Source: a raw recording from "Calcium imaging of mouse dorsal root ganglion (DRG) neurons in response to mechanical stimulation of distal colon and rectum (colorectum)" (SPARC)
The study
The authors record sensory neurons in ganglia still connected to the excised colorectum, applying mechanical stimuli (distension, mucosal shear) and then chemical stimuli (acidic hypertonic solution, inflammatory soup), to characterize chemosensitivity and locate responding neurons across spinal levels.

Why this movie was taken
It is one of many recordings across mice, ganglia and stimuli, not selected for its content. It shows the L1 DRG of mouse 20200608 (female, 19.5 weeks, zymosan group), live ex vivo, widefield. VGLUT2 neurons express GCaMP6f (brighter when calcium rises). The file name indicates mucosal shear (fluid flow along the colorectal lining); onset times are not recorded. Only a small share of a ganglion's neurons serve the colon. Top: fluorescence, reduced in size. Bottom: same field, aligned, showing each spot's rise over baseline relative to its surroundings (black none, white 4%), lightly smoothed in space and time; it hides field-wide changes and can light up with movement, focus shifts or debris. Rings or crescents there during tissue shifts are probably dust on the optics. 175 frames, 0 to 34.8 s; one in 12 of 2100 frames kept, so brief events can be missed. Scale not recorded; the record's pixel size and frame rate do not fit this file.

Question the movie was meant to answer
Do any neurons in this ganglion change calcium during mucosal shear, and if so, which and when?

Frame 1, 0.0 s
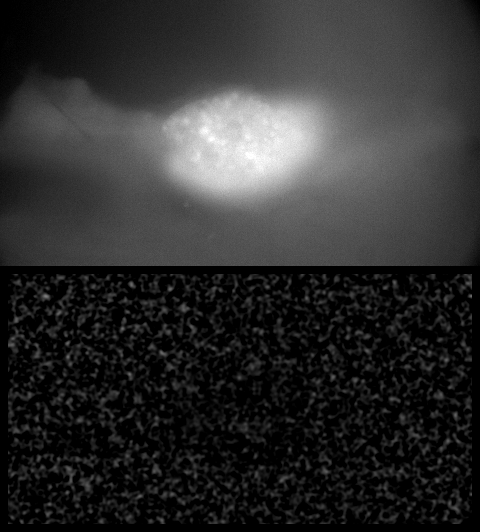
This is a dorsal root ganglion, an oval package of sensory cell bodies that stands out from dim tissue at either end, probably its root and nerve. Each neuron is pseudounipolar: one axon splits, with one branch running to peripheral tissue and the other to the spinal cord. At L1, a minority send their peripheral branch to the colorectum, largely through the lumbar splanchnic nerves. When flow shears the mucosa, mechanosensitive endings there should depolarize and fire. Spikes that invade the soma open voltage-gated calcium channels, so GCaMP6f in these VGLUT2 neurons reports firing indirectly, typically as a fast rise and a decay over about a second or less after brief firing. Zymosan in the colon is known to sensitize colorectal afferents in mice, so shear might recruit more of them here, though one ganglion cannot test that.

The ganglion appears to be at rest. Individual round somata are resolved on its upper and central surface, while its far side blurs into out-of-focus glow. A few somata are much brighter than their neighbours, but this could reflect more indicator, higher resting calcium or overlapping cells. The rise-over-baseline map shows only fine noise across ganglion and background alike, with no soma-shaped signal, so no neuron is detectably responding yet.

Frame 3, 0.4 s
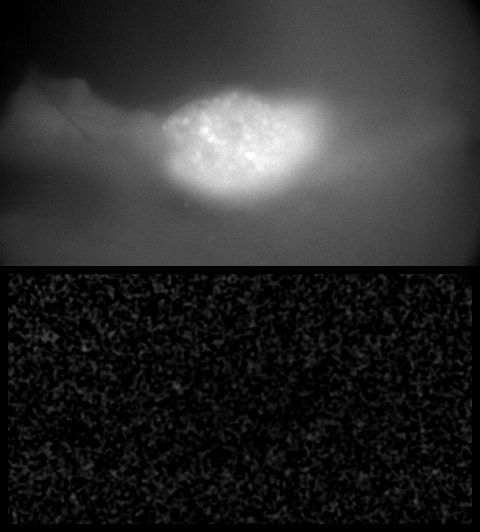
The ganglion stays at rest: over these 0.4 s no neuron shows a calcium rise that stands out from noise. The bright somata keep the same brightness relative to their neighbours, and the rise-over-baseline map holds only fine speckle that reshuffles from moment to moment and is no stronger over the ganglion than over empty background. The speckle's overall dimming since the start is probably the temporal smoothing having more frames to average, not cells growing quieter.

The steadiness of the brightest somata suggests that their brightness is not part of a fast transient, though it cannot separate high indicator content from sustained high calcium. Silence here fits either shear that has not yet begun or colonic afferents that are not firing enough to load their somata with detectable calcium; without an onset time, the two cannot be told apart.

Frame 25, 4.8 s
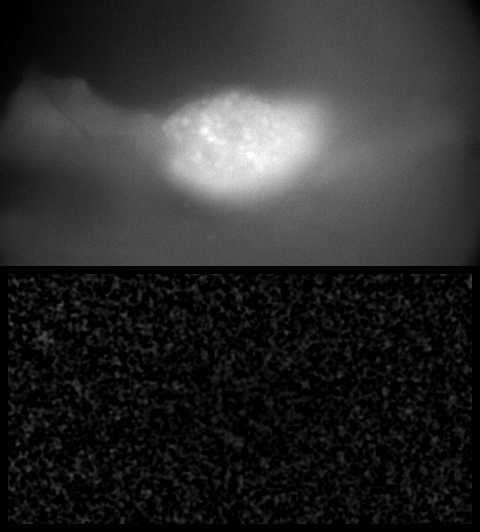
One sensory neuron has probably fired briefly while the rest stay quiet. A compact, soma-sized spot near the ganglion's upper margin strengthens from about 1.0 s, peaks at 1.4 s at roughly 2 to 3% above its surroundings, and is lost by about 2.2 s. The ganglion is still at that moment, to within a tenth of a display pixel, and neighbouring somata do not brighten, so displacement is a poor explanation. A rise and fall this short fits one or a few spikes whose calcium is then cleared. The central and brightest cells stay at baseline throughout.

Some mechanical change is also present. Faint streaks come and go along the dark line and upper edge of the tissue beside the ganglion, following existing contours rather than round cell bodies, so slight tissue movement explains them better than calcium in axons. Pulsing flow or bath currents might cause it, but this does not date the start of shear.

A weaker spot recurs at the ganglion margin nearest that tissue. It is barely above noise and partly coincides with the streaks, so residual movement is likelier than firing there.

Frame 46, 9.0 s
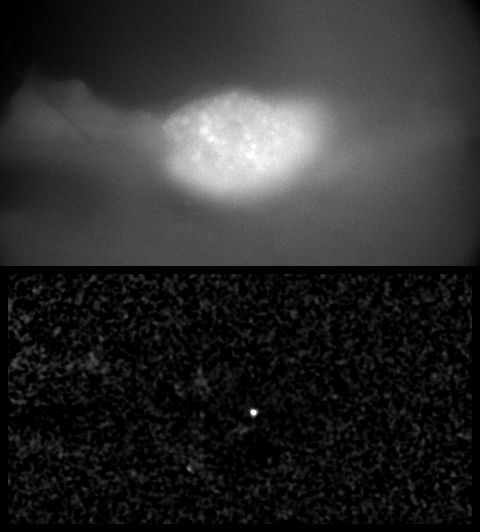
Two sensory neurons show clear calcium rises. The soma near the ganglion's upper margin, the same one that brightened at 1.4 s, brightens again: it peaks at 7.6 s and is almost back in the noise by 8.4 s, as expected after a single spike or short burst. The central soma is only faintly raised at 7.6 s, jumps by 3 to 4% within the next 0.2 s, and then stays at the top of the map's scale through 9.0 s. It is now also visible in the fluorescence, beside a steadily bright cell where little stood out before. So abrupt a start suggests several spikes in quick succession, and the plateau suggests repeated firing that reloads the soma with calcium.

Tissue beside the ganglion begins to shift at about 8.0 s, just after the central cell's rise, while the bright neighbour stays quiet, so calcium entry is the better explanation. The flickering speck below the ganglion lies outside it and is a small particle, not a cell. Shear may have driven these two cells, but without an onset time spontaneous firing remains possible.

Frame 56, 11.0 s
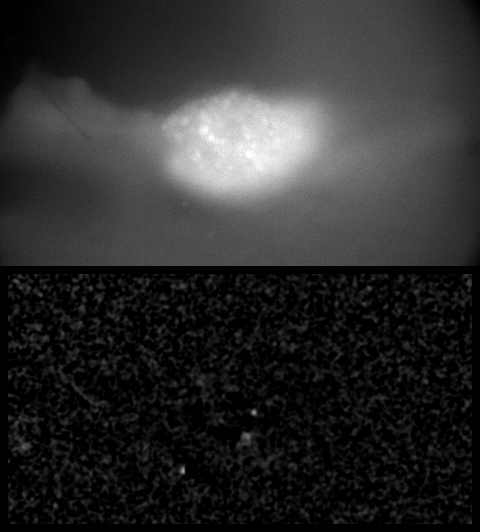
The central neuron has probably stopped or slowed its firing, and its calcium is now being cleared. Its soma holds a plateau until about 10.4 s, then declines steadily to a faint spot by 11.0 s and stands out much less in the fluorescence. A rise of more than 2 s fits a train of spikes better than one spike. The fall would reflect calcium pumping and uptake outpacing entry, plus GCaMP6f unbinding; because both the map and the soma's brightest pixels saturate, the decay may have begun slightly earlier.

A weaker, more diffuse rise beside the bright cells on the other side of the ganglion grows from about 8.4 s, peaks near 10.2 s at about 2%, and is weaker but not gone by 11.0 s. It could be a deeper, out-of-focus neuron firing modestly. It begins as the adjoining tissue starts to shift, so movement could mimic it, but it falls while the ganglion's displacement is still growing, which simple displacement would not predict.

The patch below the central cell follows a crescent at 10.0 s while the tissue is shifting, so it is probably displaced material in or on the ganglion rather than a new responder. The particle outside the ganglion shifts slightly too.

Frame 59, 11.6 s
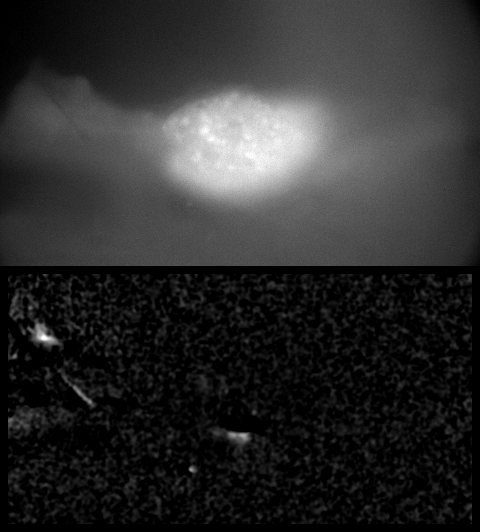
The central neuron is still clearing calcium, with no sign of renewed firing. Its spot shrinks from 11.0 s, and by 11.6 s it is faint in the rise-over-baseline map, with about a third of the plateau left in the soma. A smooth decline taking more than a second since about 10.4 s fits calcium removal and GCaMP6f unbinding after spiking ends. No new soma-shaped rise appears, and the diffuse signal near the bright cells is weak but lingers.

The larger event is mechanical. The adjoining tissue shifts, lighting its peak and the length of its dark line. The ganglion itself, which had been carried along slightly up to about 11.2 s, moves back by 11.6 s. The somata stay about as sharp as before, so a large change of focus is unlikely. Flow or a pull through the attached tissue could do this, but the movie cannot say which. The flat-edged bright bar below the central cell, paired with a dark band and wider than a soma, is what a displaced structure in or on the ganglion would produce, not calcium. Weak responses beside it would be hard to recognize during this movement.

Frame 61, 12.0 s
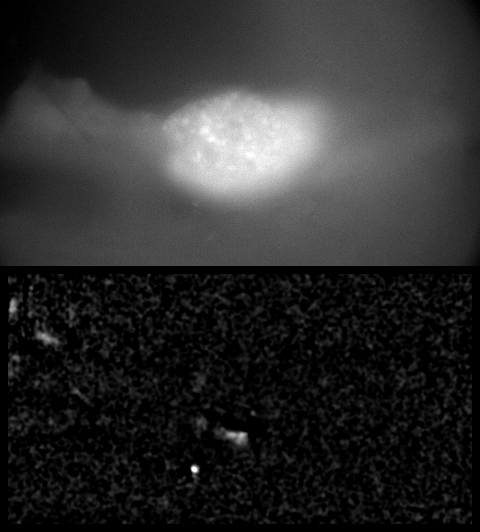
The attached tissue is relaxing back toward its earlier shape, and no sensory neuron shows a new, convincing calcium rise. The signal along its dark line and at its peak is still strong at 11.8 s but mostly fades by 12.0 s. The whole contour falls together, as expected if a tug or flow-driven bend is easing, and unlike a calcium signal confined to cell bodies. The displaced bar persists within the ganglion, so whatever produces it has not yet settled back.

The central neuron remains at a barely detectable spot, which suggests that it has not resumed substantial firing. A faint patch appears beside the bar, near a soma on the root-or-nerve side of the ganglion. It is hardly above noise and arises during movement, so weak firing is possible but unproven. The strongest new signal is the speck below the ganglion: a small particle there has been carried sideways by about a cell's width, brightening its new place. This is movement outside the cell bodies, not neuronal activity.

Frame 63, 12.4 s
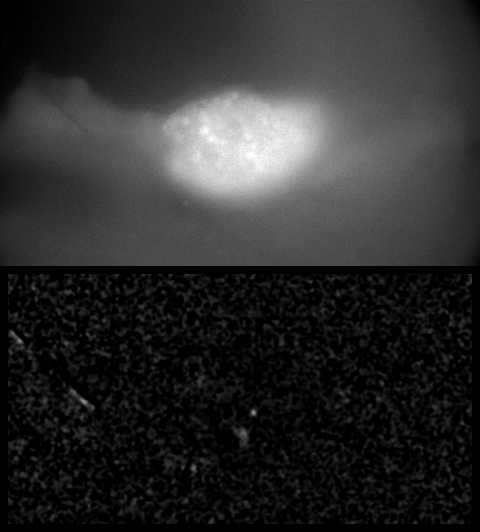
The central neuron probably takes up calcium again, in one brief step. Its spot, almost lost at 12.0 s, brightens by 2 to 3% within 0.2 s and is still raised at 12.4 s, well below its earlier peak. Calcium left from the first response could not rise, and a sudden step like this fits one or a few spikes. The step coincides with the end of the tissue movement, when the dark band beside the soma also lifts, so a contribution from the soma shifting back into place cannot be excluded.

The ganglion is settling: the displaced bar shrinks to a small patch, and the faint signal beside it fades into noise by 12.4 s, making movement likelier than firing there. The adjoining tissue is not fully at rest, because its peak quiets while a thin streak sharpens along its dark line. The particle below the ganglion has swung back to near its original place and its signal dims abruptly, as attached material would when the tissue relaxes. No other neuron responds detectably.

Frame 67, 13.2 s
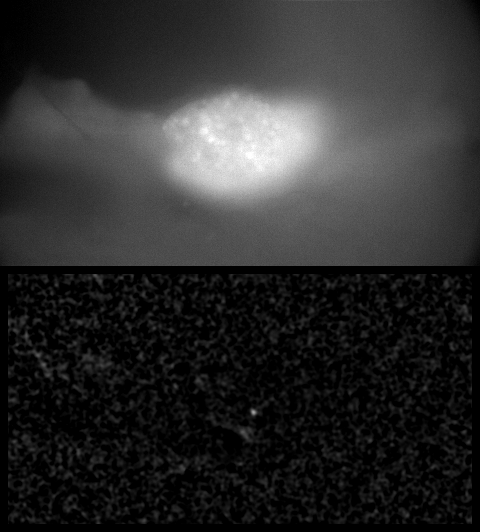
The central neuron holds a small calcium elevation rather than clearing to baseline. Its compact spot in the rise-over-baseline map persists from 12.4 through 13.2 s, dipping near 12.6 s and recovering, well below its earlier peak. Calcium left from the first response had almost gone by 12.0 s and should have kept falling, so simple residual decay fits poorly. Sparse spikes, each adding a little calcium before the last is cleared, could sustain this level. The sharpness of the somata does not change detectably over this second, so refocusing is a weaker explanation, although slight movement continues and renewed firing is likely rather than proven.

The attached tissue is easing: the streaks along its dark line disappear by about 12.8 s, leaving only a faint trace near its peak at 13.2 s. The displaced patch briefly spreads into a crescent with a dark hollow, then weakens, so material in or on the ganglion is still shifting slightly. The particle outside the ganglion makes a smaller swing to the other side and its signal is lost by 13.2 s as it nears its original place. No other neuron responds convincingly.

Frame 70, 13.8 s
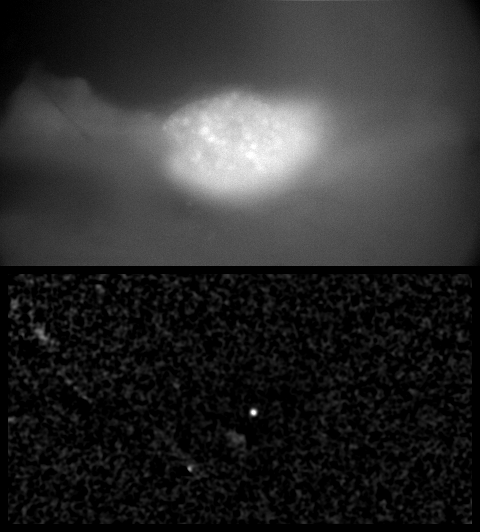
The central neuron is very probably firing again. Its small, sustained elevation climbs steadily from 13.2 s to the top of the map's scale by 13.8 s, and its soma again stands out in the fluorescence beside the steadily bright cell. Calcium left from the first response could only fall, so this climb needs new entry, most simply from spikes arriving faster than the soma can clear their calcium. It is a slower start than the first response's jump, as if the spike rate were increasing gradually. Refocusing is a poor explanation: the spot had already grown by 13.4 s, when the displaced patch was nearly gone, and neighbouring bright somata show no matching rise. This recurrence could reflect another bout of shear or ongoing spontaneous discharge.

Tissue movement resumes from about 13.6 s, along the dark line and then at the peak, and the displaced patch returns faintly. The speck below the ganglion reappears as a one-sided edge as its particle moves slightly again, so it is attached material shifting with the tissue rather than freely drifting debris. No other neuron responds convincingly.

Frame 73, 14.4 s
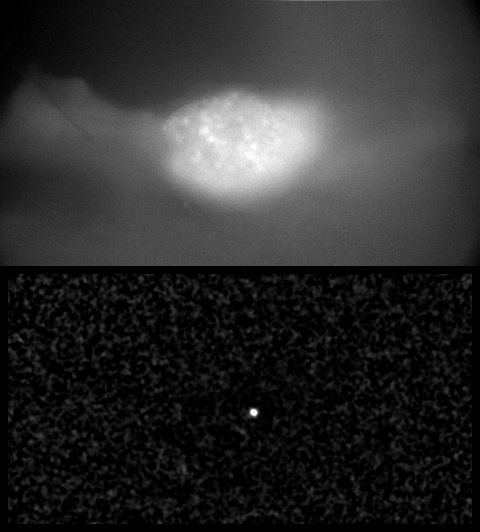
The central neuron keeps firing, by the best reading, while the tissue around it quiets. Its soma holds at or near the top of the map's scale from 13.8 through 14.4 s, its spot slightly fuller by the end. Brief calcium entry should have begun to clear over this time, so the plateau suggests that continuing spikes are replacing the calcium being removed. Because the map and the soma's brightest pixels both saturate, they cannot show whether firing is steady or still accelerating.

Movement now separates cleanly from calcium. The signal at the adjoining tissue's peak and along its dark line weakens from 14.0 s and is in the noise by 14.4 s, as is the displaced patch, yet the neuron does not dim with them. That makes motion or refocusing a poor explanation for this second response. The speck outside the ganglion also fades as its particle settles back to its original place, and it remains non-neuronal. No other neuron joins in, which argues against broad recruitment here, though not for shear over spontaneous discharge.

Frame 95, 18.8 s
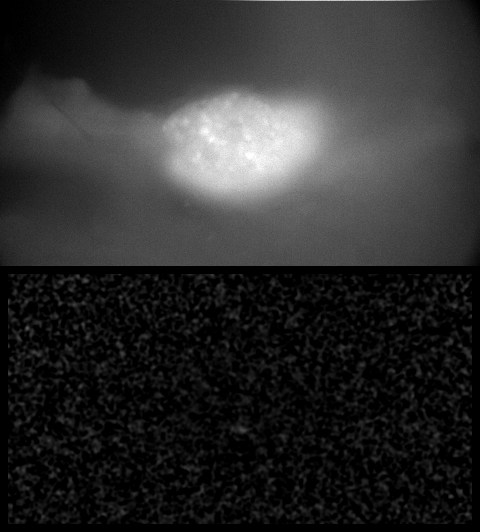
The central neuron has ended its second bout of firing and cleared its calcium. Its soma is still bright at 15.2 s, much dimmer by 15.8 s and in the noise by 16.6 s, and it no longer stands out beside its bright neighbour. As after the first response, the fall takes a little over a second, as expected when pumps and uptake remove calcium once spikes stop. Two responses separated by partial recovery suggest bursts of firing, whether shear-driven or spontaneous.

The upper-margin neuron probably fires again. Its spot is faint at 15.8 s, peaks at 16.4 s at about two-thirds of its 7.6 s height, and is gone by 17.4 s, in the same soma that brightened at 1.4 and 7.6 s. The tissue is still then, so one or a few spikes are the best reading. The cell's brief, widely spaced transients contrast with the central cell's long plateaus, which suggests that the two neurons are driven differently.

The adjoining tissue shifts again at 17.2 to 18.0 s, and the displaced patch returns. The central neuron stays silent throughout, so such movement neither mimics its signal nor reliably triggers its firing.

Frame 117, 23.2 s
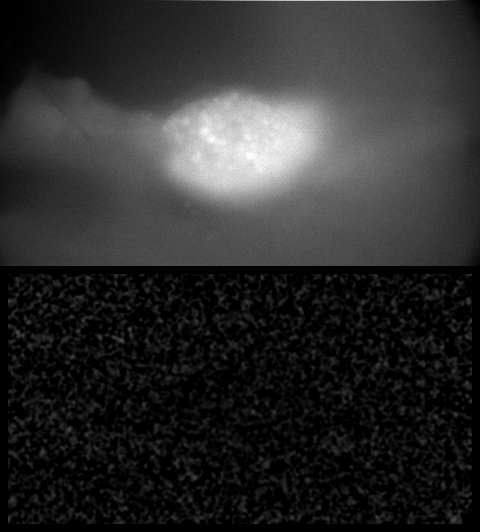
The sensory neurons are mostly quiet, but the central one is not wholly silent. At about 19.2 to 19.4 s its soma brightens by 1 to 2% over its surroundings and is back near baseline within half a second, as expected for a single spike or a very short burst. A second, still weaker elevation begins near 22.6 s and is present at 23.2 s. Neither grows into a plateau like the two earlier bursts, and the upper-margin neuron stays at baseline. The central cell therefore seems to keep discharging sparsely between bursts, which fits ongoing excitability at least as well as a bout of shear that has ended. These rises are small, and other single spikes could have decayed unseen.

The attached tissue makes one small, brief shift around 21.0 s, when its edge and dark line light up and the displaced patch and the speck outside the ganglion reappear; nearly all of this is gone by 21.8 s. No soma responds, again suggesting that movement of this size is not what drives the central neuron.

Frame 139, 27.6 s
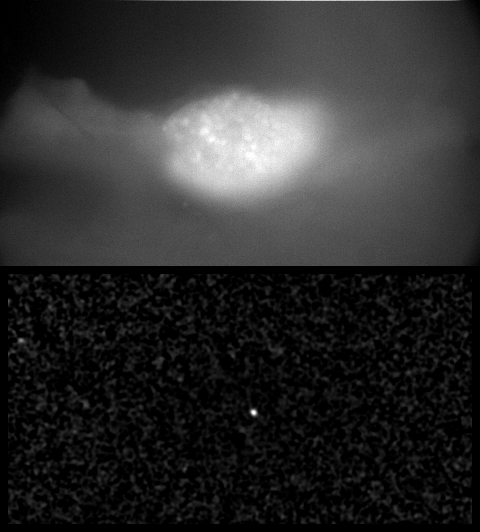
The central neuron is very probably firing a third burst, and small calcium transients lead up to it. Its soma brightens briefly by about 2% near 23.6 to 23.8 s and again near 25.0 to 25.2 s, falling back between them, before it climbs from about 26.0 s and first reaches the top of the map's scale at 26.8 s. It is still high at 27.6 s, with a dip near 27.2 s, and again stands out in the fluorescence beside its steadily bright neighbour. Isolated transients giving way to an uneven climb suggest single spikes or doublets that become frequent enough for their calcium to sum. This differs from the first response's jump within 0.2 s. The attached tissue is nearly still, with only a weak spot at its outer edge at 27.6 s, so movement cannot readily explain the rise.

About 10 s therefore separates this burst from the last, with sparse activity in between. This weakens the idea of one shear bout or lasting adaptation. The unequal gaps fit irregular spontaneous discharge, but repeated or continuing shear could also produce them. A soma close to the central cell, farther from the adjoining tissue, may rise by just under 1% around 25 s, but this is close to the noise.

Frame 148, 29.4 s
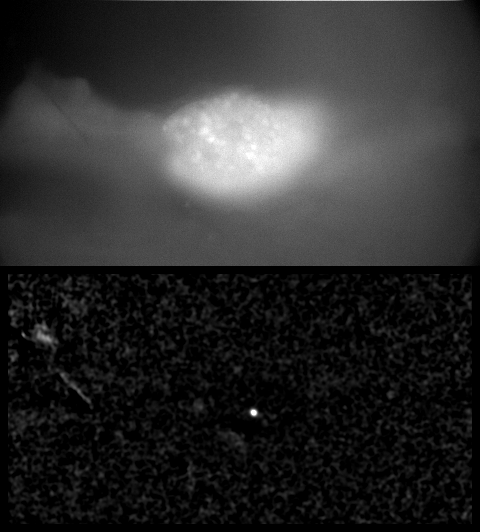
The central neuron is near the end of what is now its longest sustained response. Its soma stays close to the top of the map's scale from 26.8 s, keeps filling until about 28.8 s, and is slightly past its fullest by 29.4 s. The two earlier responses fell within little more than a second once entry stopped, so more than 2.5 s at this level needs spikes to keep reloading the soma. The gradual filling suggests that the spike rate increased until about 28.8 s and may now be falling, though saturation blurs this.

The attached tissue is still until 28.8 s, then shifts at its peak and dark line from 29.2 s. Because calcium rose well before this, the movement cannot have produced the signal. In the first response, too, a shift followed the rise; a shared cause such as flow or gut contraction is possible, but other shifts came without firing.

A weak, diffuse patch appears from about 29 s beside the bright cells on the root-or-nerve side. It lies on the opposite side of that bright pair from the patch seen near 10 s, so it is a different source. It emerges close to the tissue shift, so either displacement or modest firing in a blurred soma could explain it.

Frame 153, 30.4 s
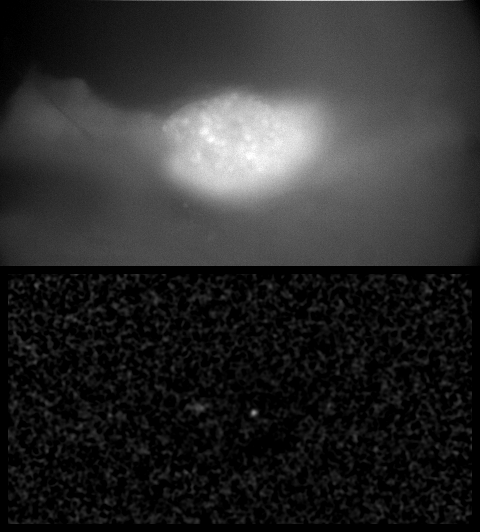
The central neuron has probably stopped or sharply slowed its firing, and it is clearing calcium from its third and longest response. Its soma begins to dim by about 29.6 s and falls steadily to a small, moderate spot at 30.4 s, and it stands out less in the fluorescence. As after the earlier bursts, a decline over about a second fits pumps and uptake overtaking entry. The remaining signal, about half the plateau, may be calcium not yet cleared, or a few late spikes.

The attached tissue relaxes over the same interval, its peak and dark line fading by about 30.0 s, and the displaced patch below the central cell goes too. Yet the diffuse patch beside the bright cells on the root-or-nerve side becomes clearer and persists through 30.4 s, at a little over 1%. Because it outlasts the shift, modest firing in a soma there, perhaps a deep one, is now more plausible than displacement. A lingering focus change, with darkened areas around it at 30.0 s, could still mimic it.

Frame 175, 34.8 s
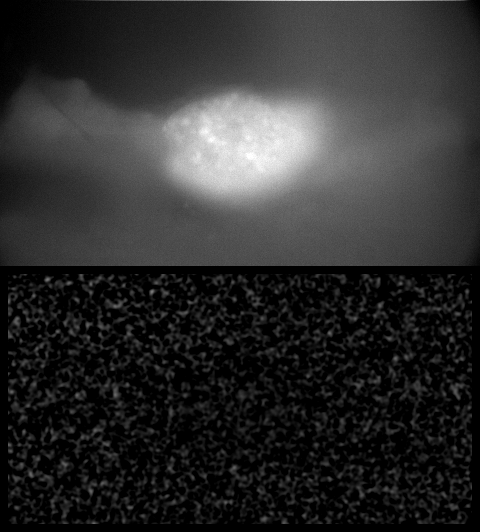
The central neuron has finished clearing calcium from its third burst: its soma is only a faint spot at 31.2 s and in the noise from about 31.8 s, with no renewed rise before the recording ends.

A second cell may have stayed active longer. The diffuse patch beside the bright somata on the root-or-nerve side outlasts the central response, is strongest around 32 to 33 s at about 1.5%, falls quickly from about 33.4 s and is nearly lost by 34.8 s, when noisier smoothing at the movie's end could hide a remnant. It persists at 31.2 and 31.8 s while the attached tissue is almost still, so modest, sustained firing in a deep or blurred soma is now likelier than displacement. The ganglion does drift slowly throughout this period, but the drift continues as the patch fades. A local focus change remains possible.

Overall, one neuron responds clearly in three bursts with small transients between them, and one near the upper margin responds briefly three times, at 1.4, 7.6 and 16.4 s. Two diffuse sources at different sites, one near 10 s and this one, are only possible responders. Such sparse activity suits a ganglion with few colonic afferents, but without stimulus times shear cannot be distinguished from spontaneous firing.

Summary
Colonic sensory neurons keep their cell bodies in this ganglion and their endings in the gut. When mechanical force or intrinsic excitability makes them spike, calcium enters the soma and GCaMP6f brightens, then dims as pumps and uptake clear it. Here most neurons stayed at baseline. A neuron near the upper margin responded briefly at 1.4, 7.6 and 16.4 s, each time as one or a few spikes would. One central neuron produced three longer responses, probably bursts of spikes: from about 7.7 to 12 s, starting abruptly; from 13.2 to 16 s, after a small elevation from 12.2 s; and from 26 to 31 s, climbing unevenly. Small transients at about 19.3, 23.7 and 25.1 s fell between the last two. Each burst decayed over little more than a second, as clearance overtook entry. Two diffuse signals lay on either side of a pair of bright somata, one peaking near 10 s and the other lasting from about 29 to 33.5 s; either could be a deep neuron. The attached tissue shifted repeatedly, but its movement did not match the central neuron's signal.

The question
The movie answers this partly. Yes, at least two neurons change calcium. The central one is at baseline at 0.0 s, high from 7.8 to 10.4 s, falling by 11.0 s, high again from 13.8 to 15.2 s, high from 26.8 to 29.4 s, and back at baseline from about 31.8 s. It stayed high at 14.4 s after the tissue had settled, so movement is a poor explanation. The upper-margin neuron's three transients are small but recur in one soma while the ganglion is almost still. The two diffuse sources are only possible. Whether shear caused any of this cannot be told from this movie, because its onset is unknown. Other recordings of this ganglion lean against shear as the central cell's main drive: a soma at the same place was active within the first seconds of two distension recordings, before the ganglion moved, and barely responded in another shear recording. Purely mucosal afferents are also rare in the splanchnic supply (PMC6288476). Brief or weak responses may be missed.

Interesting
1. The central neuron fires in bursts with unequal gaps and sparse transients between them. Spontaneous discharge, perhaps raised by zymosan, now seems likelier than shear alone, given its activity in the other recordings. I am confident of the bursts but only moderately of their cause. Timed shear, matched no-flow recordings and control mice would separate these; blocking the nerve between gut and ganglion would test whether the spikes arise in the periphery.

2. The bursts begin differently: the first within 0.2 s, the second after a small elevation from 12.2 s, the third after isolated transients from 23.6 s. Sparse spikes may sometimes accelerate into a burst. My confidence is moderate, because tissue movement overlapped the 12.2 s step. In other mouse ganglia GCaMP6f resolved single spikes up to about 4 Hz (PMC6513768), so full-rate imaging with simultaneous soma recording could show the spike pattern.

3. The two diffuse signals each rose during or soon after a central burst, but at different sites. The cells could share a receptive field or a gut contraction, or be coupled through satellite glia or directly, as reported in mice with colonic inflammation (PMC4602093). My confidence is low: the earlier site also lights up in other recordings of this ganglion, so movement or focus remains possible. Confocal imaging, local probing of the colon and gap-junction blockers would test this.

